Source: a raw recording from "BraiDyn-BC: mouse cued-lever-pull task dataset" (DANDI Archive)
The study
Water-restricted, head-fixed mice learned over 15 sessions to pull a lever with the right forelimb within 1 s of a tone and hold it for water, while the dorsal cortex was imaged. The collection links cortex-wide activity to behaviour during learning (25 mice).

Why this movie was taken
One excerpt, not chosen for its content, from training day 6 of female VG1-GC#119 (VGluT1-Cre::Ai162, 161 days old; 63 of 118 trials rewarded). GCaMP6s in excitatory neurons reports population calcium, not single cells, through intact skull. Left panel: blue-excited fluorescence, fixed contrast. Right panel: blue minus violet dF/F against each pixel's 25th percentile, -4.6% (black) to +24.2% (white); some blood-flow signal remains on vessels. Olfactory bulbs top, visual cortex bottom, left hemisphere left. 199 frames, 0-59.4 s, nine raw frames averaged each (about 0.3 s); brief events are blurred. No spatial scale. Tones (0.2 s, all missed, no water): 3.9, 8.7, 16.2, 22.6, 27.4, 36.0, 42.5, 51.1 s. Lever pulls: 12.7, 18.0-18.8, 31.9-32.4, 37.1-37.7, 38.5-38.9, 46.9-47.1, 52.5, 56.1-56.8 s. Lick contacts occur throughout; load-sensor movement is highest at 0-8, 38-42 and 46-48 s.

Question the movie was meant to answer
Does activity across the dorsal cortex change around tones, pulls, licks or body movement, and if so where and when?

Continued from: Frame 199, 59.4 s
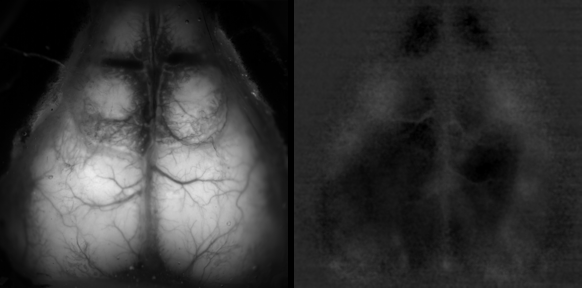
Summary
Excitatory neurons across this mouse's dorsal cortex alternated between quiet periods and shared bilateral surges lasting about one to three seconds, superimposed on regional sequences. Nearly every large surge came with licking: in eleven of twelve contact bouts the cortex reached half its rise within about 0.3 s of the first contact, and the twelfth (2.3 s) fell within a surge. The surge around the second pull (18.6 s) had no contact. Licks came in bouts, some with pulls (32.1, 37.2, 56.4 s), some before them (12.3, 45.9, 51.6 s) and some without (1.2, 8.1, 21.9, 26.4, 40.8 s). Arousal, body movement and feedback probably shared in the drive.

In several episodes frontolateral cortex activated first, followed by somatosensory cortex (17.7 to 18.6, 25.5 to 26.4, 50.4 to 52.2 s). Frontal cortex usually faded first, while somatosensory or visual cortex outlasted it (13.5, 48.9 s). By 59.4 s weak frontolateral activity had restarted above a low posterior cortex.

The olfactory bulbs followed somatosensory cortex with a delay of about 0.3 to 0.6 s (correlation 0.75), on top of dips of their own. Slow GCaMP6s decay shapes the falls, and delayed blood inflow probably deepens the lows. Because the reference is each pixel's 25th percentile, modest negative values alone do not show inhibition.

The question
Partly. Licks show the tightest link: frontal, somatosensory, retrosplenial and visual cortex rise together on both sides. The same mouse showed lick-linked rises in a later session, though there licks and pulls mostly coincided. Body movement matches well too: its two-second averages correlate with medial somatosensory signal at 0.92, too coarsely to time brief dips (7.2, 39.9 s). In other work movement-related activity spans the whole dorsal cortex (PMC8324299). Activity also changes around all eight pulls, but for most of them licking is a sufficient alternative. A modest left bias at 32.1 and 37.2 s was brief; a larger lateral one around 47.1 to 47.7 s came mainly from right-sided decay, so right-forelimb specificity is not shown. Tones have no consistent cortex-wide effect. Brief rises near four of eight (3.9, 16.5, 36.0, 42.9 s), clearest in midline cortex at the first and last of these, are candidates only: the evidence is weak and similar midline rises occur without tones (30.3, 34.8 s). One minute of missed trials cannot establish causes or learning.

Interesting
First, frontolateral cortex repeatedly activates while posterior cortex is low and no lick is registered: before licks (25.5, 50.4 s), before a pull (17.7 s) or before neither (19.8, 59.1 s). This could be preparation or small face movements; the region's face and mouth field overlaps forelimb territory (PMC10255067). I am confident of the recurrence, less of the interpretation. Face video and silencing this area would test it.

Second, the bulbs often dip before or early in surges and peak as cortex quiets (20.1 to 23.4, 31.8 to 33.6, 54.3 to 57.6 s). Breathing or sniffing could link them, but blood signal makes confidence moderate to low. Nasal airflow recording, with a calcium-insensitive fluorophore as control, would help.

Third, paired midline strips, probably retrosplenial, flash when lateral cortex is low (30.3, 34.8, 54.9 s) and participate weakly in many surges, yet sometimes rise at tones (3.9, 42.9 s). They could mark a quiet-state network, an alerting response or uneven blood clearance; confidence is low. More tones on quiet, movement-free trials, pupil tracking and local electrophysiology would distinguish these.

